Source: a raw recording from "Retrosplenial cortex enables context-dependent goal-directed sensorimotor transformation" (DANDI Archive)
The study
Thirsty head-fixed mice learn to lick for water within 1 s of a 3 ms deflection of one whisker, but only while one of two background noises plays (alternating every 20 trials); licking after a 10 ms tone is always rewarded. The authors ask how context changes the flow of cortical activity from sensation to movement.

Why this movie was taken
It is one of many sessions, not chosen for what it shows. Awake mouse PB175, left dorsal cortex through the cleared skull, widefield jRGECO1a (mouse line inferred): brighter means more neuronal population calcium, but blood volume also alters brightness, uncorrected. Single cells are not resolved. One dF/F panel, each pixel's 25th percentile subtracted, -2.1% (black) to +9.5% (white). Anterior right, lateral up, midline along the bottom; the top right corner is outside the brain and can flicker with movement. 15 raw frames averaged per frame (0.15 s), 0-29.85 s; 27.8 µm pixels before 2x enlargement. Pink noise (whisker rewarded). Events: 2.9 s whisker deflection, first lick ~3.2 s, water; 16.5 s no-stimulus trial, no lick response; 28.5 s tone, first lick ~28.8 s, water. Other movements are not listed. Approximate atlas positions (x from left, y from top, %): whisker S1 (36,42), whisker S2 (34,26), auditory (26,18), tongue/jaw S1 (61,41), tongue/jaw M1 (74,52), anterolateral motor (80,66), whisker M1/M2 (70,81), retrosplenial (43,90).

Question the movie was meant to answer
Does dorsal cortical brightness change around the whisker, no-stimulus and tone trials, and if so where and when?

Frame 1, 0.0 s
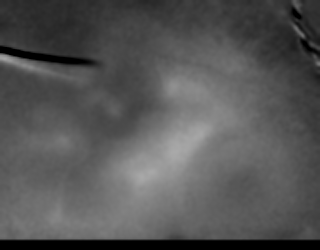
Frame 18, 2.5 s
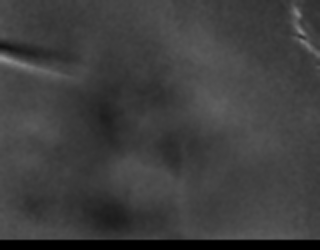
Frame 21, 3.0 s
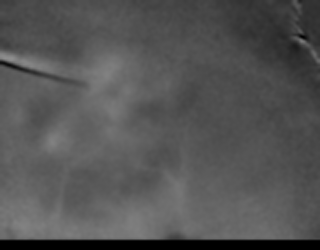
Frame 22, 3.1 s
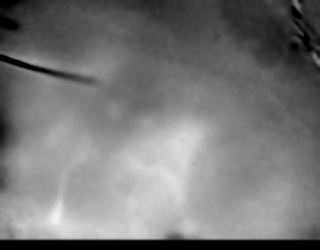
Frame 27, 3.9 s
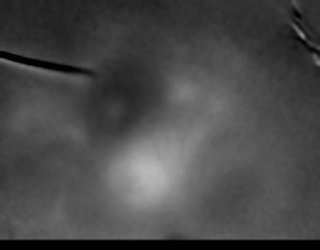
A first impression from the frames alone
The three strongest or longest limb bouts each end shortly before one of the three trials. Seen: strong limb activity occupies 0.5-2.1 s (deflection 2.9 s), peaks at 13.8 s and is nearly over by 15.2 s (no-stimulus trial 16.5 s), and peaks at 25.9-26.4 s and fades by 28.1 s (tone 28.5 s). Bouts between trials (8.0, 10.4, 12.0, 19.8, 23.6 s) are weaker or briefer. The earlier notes treated these as unrelated background. Inference: trial launch may depend on a quiet period, an unlisted apparatus cue may precede trials, or the mouse may anticipate trial timing and move, then still itself. With three trials, chance remains quite possible. It matters because each stimulus would then arrive in a post-movement cortical state.

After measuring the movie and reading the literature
Movement bouts before trials: not shown beyond chance
In one half-minute clip a strong burst in the mouse's presumed limb cortex came shortly before all three trials, but the same was true of only 1 of 13 trials in four other calcium clips, so chance, perhaps helped by the task's rule against licking before a trial, is enough to explain it.

The claimed link between limb bouts and trials is not established. The decisive test, aligning cortex, video and licks to every trial of the session, could not be run. What could be run mostly went against it.

What is seen is real. Presumed limb and trunk cortex (identified by position) is strongly active at 0-2.4, 11.85-15.0 and 25.95-27.45 s, ending 0.5, 1.5 and 1.1 s before the three trials. Other bouts between trials are shorter and weaker, though post-stimulus licking bouts match the first in height. Limb movement itself was not observed.

In four other calcium clips, only 1 of 13 trials follows a comparable bout, and 0 of 3 in the same mouse's other session. A looser criterion gives 3 of 13. The largest bout came last in 2 of 2 gaps here and 0 of 4 elsewhere. Within its own gap each real trial lies at the 76th and 95th percentile of possible times. Two tests favour a link (p about 0.003 and 0.03), but both used a window chosen from the same data. Frame averaging and baseline subtraction cannot create the pattern; picking it out of one half-minute excerpt with two complete gaps easily could.

The idea that trials wait for a quiet period is half right and printed: a trial requires a final 2-5 s without licking. A bout containing licks might therefore delay the trial. This clip's two gaps are long, and each holds a lick-like cortical pattern 4.65 and 2.55 s before the trial. Across five clips such a pattern falls 2-5 s before trials in 3 of 5 long gaps and 0 of 6 short ones, with none in the last 2 s in 11 gaps. Yet this is not significant (Fisher p 0.061; 0.08-0.18 at other thresholds), two long gaps lack it, and the pattern is not specific to licking. The rule's part in these bouts is untested. A demand for limb stillness over 2 s is contradicted: limb signal reached 6-9% in the last 2 s before 3 of 3 trials here.

The reader's consequence, stimuli arriving soon after movement, holds for these three trials only. The nearest paper is the source itself, which states the no-lick rule and reports pre-stimulus jaw, whisker and pupil differences. Related tasks gate trials on no licking or a still wheel. Anticipatory fidgeting is not excluded in this session but has little support. Nothing new remains beyond a coincidence in one clip.

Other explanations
Mouse anticipates trial timing, fidgets, then stills itself: about 7%. For: bounded intervals; 3 of 3 trials here; the two naive tests. Against: 1 of 13 trials elsewhere, 0 of 3 in the same mouse's other session; no special quiet in the last 0.45 s. That other session was a whisker-not-rewarded block, so context could differ.

Unlisted apparatus cue: about 2%. For: nothing specific. Against: bouts start more than 2.9, 4.65 and 2.55 s before trials, not at a fixed lead; Methods passages read mention no pre-trial cue.

Artefact or blood as the whole source: about 1%. Focal patch rising in 1-2 frames; tdTomato has slow drift without fast focal bouts. Against dismissing it wholly: edge jitter, outside-brain brightness and vessel contrast change with bouts, and there is no haemodynamic correction.

Processing: 0.15 s averaging and smoothing blur edges by about a frame and cannot make multi-second bouts; subtracting one constant per pixel cannot place them before trials. Excerpting could make the coincidence: only two complete gaps were seen, every clip starts 2.9 s before a trial, and a first reader selected this pattern from many possible ones.

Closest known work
Nearest: PMC13313688 (opened): same data; states the no-lick rule and measures orofacial movement and cortical correlations before stimuli; does not, in passages read, align limb bouts to trials.
PMC11422591 (opened, passages): whisker-to-lick task, 8-13 s interval and 4.5-5.5 s no-lick period, licking aborts trial onset; same kind of rule; accumbens dopamine, not cortex.
PMC7758730 (opened, passages): widefield cortex; stimulus only after 0.5-2.0 s of wheel stillness, cortical state in that window analysed; enforces wheel stillness, visual stimuli.
PMC7901152 (opened, passages): intervals drawn to discourage timing; electrophysiology.
PMC8285666 (opened, passages): widefield delay activity largely follows anticipatory movements; after a cue, not before an unsignalled trial.
Left as new: only the coincidence in this one clip, which was not shown to be a regularity.

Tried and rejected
Independent shuffle p=0.003: not relied on, since bouts are autocorrelated and the window was post hoc. Lick-template matching to time unrecorded licks: finds the main clip's known licks (r 0.96-0.97; whisker and tone templates correlate 0.87), but these partly built the template and it also matches other bouts, so it cannot identify licks. Rule test over 11 gaps at four thresholds: suggestive direction, Fisher p 0.061-0.18, not established. Outside-brain darkening and vessel contrast as lick markers: alike at 3.15, 25.95 and 28.8 s but inconsistent elsewhere. Bout thresholds 1.5, 2, 3%: main ordering stable, others mixed. Limb-minus-whole-field contrast: ranks 0.75 and 0.98, and its last 0.45 s was the quietest of its gap before the second trial (rank 0.00) but not before the third (0.34).

